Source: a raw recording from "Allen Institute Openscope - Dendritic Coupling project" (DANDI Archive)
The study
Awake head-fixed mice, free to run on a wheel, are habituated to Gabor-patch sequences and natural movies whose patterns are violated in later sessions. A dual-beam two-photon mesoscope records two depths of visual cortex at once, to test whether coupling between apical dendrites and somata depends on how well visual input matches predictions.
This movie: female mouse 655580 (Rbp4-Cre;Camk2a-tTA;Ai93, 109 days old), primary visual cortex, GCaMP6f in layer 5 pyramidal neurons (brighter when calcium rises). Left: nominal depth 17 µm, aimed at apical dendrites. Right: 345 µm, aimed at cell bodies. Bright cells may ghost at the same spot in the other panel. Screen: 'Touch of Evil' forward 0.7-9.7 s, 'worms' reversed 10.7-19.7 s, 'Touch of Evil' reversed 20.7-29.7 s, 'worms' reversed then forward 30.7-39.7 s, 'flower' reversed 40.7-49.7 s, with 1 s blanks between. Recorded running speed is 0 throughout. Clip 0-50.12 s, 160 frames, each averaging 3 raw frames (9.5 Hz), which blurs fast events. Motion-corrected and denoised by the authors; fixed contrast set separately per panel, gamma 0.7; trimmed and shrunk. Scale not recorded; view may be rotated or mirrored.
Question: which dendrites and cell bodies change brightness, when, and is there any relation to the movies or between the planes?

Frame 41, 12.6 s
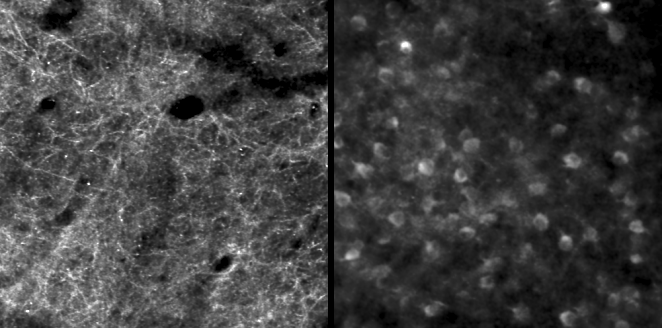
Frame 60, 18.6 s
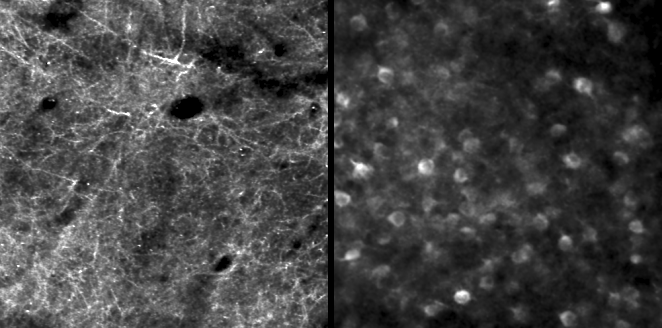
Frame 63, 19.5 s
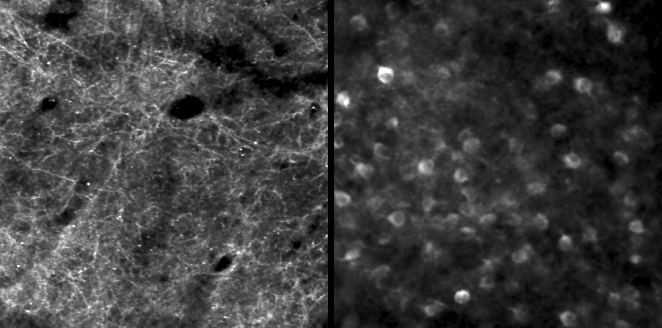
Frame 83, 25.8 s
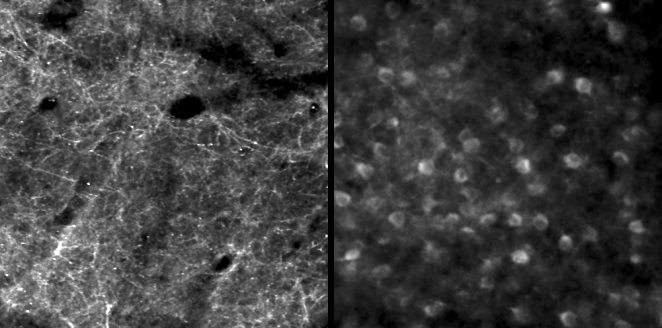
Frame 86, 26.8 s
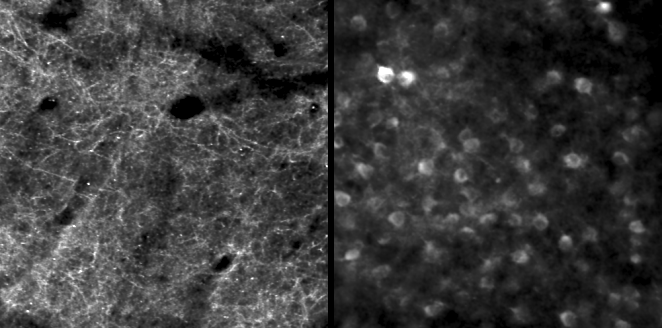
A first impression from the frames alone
One layer 5 neuron fires at five particular clip transitions and skips the others. Frames: matching positions between sheets shows that the soma bursting at 41.3 s is the same cell that burst at 9.8-10.1, 11.3-11.7, 29.9 and 31.5 s; the notes did not make this link. Its bursts fall about 0.1-0.4 s after the end of both 'Touch of Evil' clips and about 0.6-1 s after the onset of both 'worms' clips and of 'flower'. It is a dim ring soon after both 'Touch of Evil' onsets (1.3, 21.4 s) and after the ends of both 'worms' clips and 'flower' (19.9, 40.0, 50.1 s). Knowledge: some V1 neurons respond to luminance or contrast steps. Inference: one rule would fit all ten transitions, for example a brightness change of one sign if 'Touch of Evil' is darker than the blank and the other clips brighter, or a response to particular image content. This is stimulus relation carried by one cell even though the population shows no broad onset response. Reservation: the rise near 29.6 s is within a frame of the clip end, so offset timing is uncertain.

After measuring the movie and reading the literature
One visual-cortex cell often fires at film changes
In a 50-second recording, five of six large bursts of one deep-layer visual-cortex neuron in a mouse followed the start or end of a film clip, but when the same cell was found again five days later only one small burst clearly fitted the pattern, so a true link to the films is not established.

Two needed tests came out against the finding and one cannot be run. Correcting for having picked one cell among 47 active ones leaves p=0.085. In the same cell five days later the full rule is not reproduced (p=0.21). The decisive test, many repeats with photodiode times and stimulus luminance, needs the full session.

What is seen is sound. One soma at x=287, y=157 of the deep panel rises from about 670 to 967-1250 raw units after both 'Touch of Evil' ends, both 'worms' starts and the 'flower' start, while its surroundings stay flat. The first reader was right that these bursts belong to one cell, but missed a sixth, in mid-clip at 24.6-24.9 s. So five of six large bursts follow a transition. Delays differ: about 0-0.4 s for the ends, 0.5-0.8 s for 'worms'. Averaging and denoising limit timing to about 0.3 s but could not make these transients; a 50 s excerpt can make a rule appear by selection.

The same field was imaged again, and the soma was re-identified (local match 0.68). 'Touch of Evil' reversed ended and the cell rose, small but confined to the soma. At the other 'Touch of Evil' end it was already rising about 0.7 s early. It was silent at both 'flower' starts, one of which began with the same reversed clip that had driven it strongly, and at the 'worms' start. Its largest burst, at 7.2-7.9 s, was in mid-clip. Eight of 93 cells rise at least as much at the one clean transition, so that agreement is weak.

Across both sessions, three of four 'Touch of Evil' ends have a clean burst and one is ambiguous, against none of four fully observed ends of other clips. That favours, at about 45%, a visual response to this clip giving way to blank, with less stable responses to other clip content. Chance, at about 40%, is nearly as good. A single brightness rule for all ten transitions is unlikely (about 7%). Luminance sign, receptive field, eye movement and mechanism are untested, and the claim reaches one cell in one mouse. The population shows no locking, and no matching dendrite was found.

The nearest paper opened, PMC10192216, describes mean responses at stimulus onset and offset in a sister dataset. Movie episodes that change over weeks (PMC8397750) and single-sign luminance cells (PMC9072422) are known. What would be new, a stable preference for one clip's end, is not established.

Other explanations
1) Chance alignment of a sparsely bursting cell noticed among about 50 active ones: about 40%. FOR: familywise p=0.085; off-transition bursts in both sessions; full rule not repeated (p=0.21); 8 of 93 cells match its later rise. AGAINST: repeat correlation 0.88 between 9.7-15.1 and 29.7-35.1 s (3rd of 97) and unique strength at both TOE ends.
2) One brightness-sign rule for all ten transitions (the first reader's): about 7%. AGAINST: 0 of 3 predicted starts five days later, including one 'flower' start that begins with the same reversed clip as the one that drove a burst of 1125; latencies differ. In the later session the TOE-end response is visible, so a response of similar relative size at flower should have been; running, drift and blur may excuse it. 'Worms' starts forward there, so that test is weaker.
3) Eye movement, blink or arousal at transitions: about 6%. No pupil data; running zero. No population event.
4) Artefact: about 2%. Ring flat, soma shape kept, same spot in the left panel changes 3.5% as much. Projection and excerpting: these are single planes, not projections; averaging 3 frames blurs timing by about 0.3 s and authors' denoising can smear it, but neither creates a tenfold soma transient. The 50 s excerpt out of about 65 min can create an apparent rule by selection; that belongs to rival 1.

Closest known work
Nearest: PMC10192216 (opened, passages): same institute, somata and apical dendrites in mouse visual cortex; population-mean responses at stimulus onset and offset. Differs: Gabors and squares, no natural movie, no single-cell selectivity for clip. What is left as new: only that one cell may prefer one clip's end, which is not established.
PMC8397750 (opened, passages): mouse V1, 'Touch of Evil', sparse time-locked episodes whose rates change over weeks; no clip-end analysis in the passages read.
PMC8397766 (opened, passages): drift of V1 natural-movie responses across sessions; would fit loss of responses.
PMC9072422 (opened, passages): 55% OFF, 27% ON, 18% both, in mouse V1 layers 2/3-4, anaesthetised; single-sign luminance cells are ordinary there; layer 5 not covered.
PMC10619982 (opened, passages): most visual neurons are movie-tuned.
PMC12893793 (opened, passages): mean luminance changes V1 responses in mixed directions; not transitions.
PMC6974354 (abstract only): L5 soma-tuft coupling.

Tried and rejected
- Full rule in the later session: 28.6% of firing in the windows, p=0.21; all ten transitions p=0.42. Came out against.
- Distinctiveness of the later TOE-end rise: 8 of 93 cells rise by 5 MAD or more (target 4.9). Came out against.
- Familywise correction in the main clip: p=0.085. Came out against.
- Population locking, observed vs expected onsets in the windows: 26/35.8 main, 33/34.6 rec_15984880, 24/16.4 rec_15983557, 14/25.1 rec_15985144.
- Other cells: 3 other cells have comparable repeated peaks in the two 'worms' segments, with repeat correlations 0.78, 0.21 and 0.83; repeated activity there is not peculiar to this cell.
- Matching dendrite: best pixel r=0.62, time-shifted copies reach 0.45-0.62; none shown, absence not proven.
- Light leak: no usable step; darkest pixels are near the display floor.
- Rise-size statistic for 'worms' starts gave p=0.95, and for all five p=0.89, because the preceding burst's decay raises the baseline; replaced by decay-corrected estimates, whose five-window p=0.006 used windows chosen after seeing the data and is not counted.
- Gabor movie: no clip ends; one burst near 40 s.

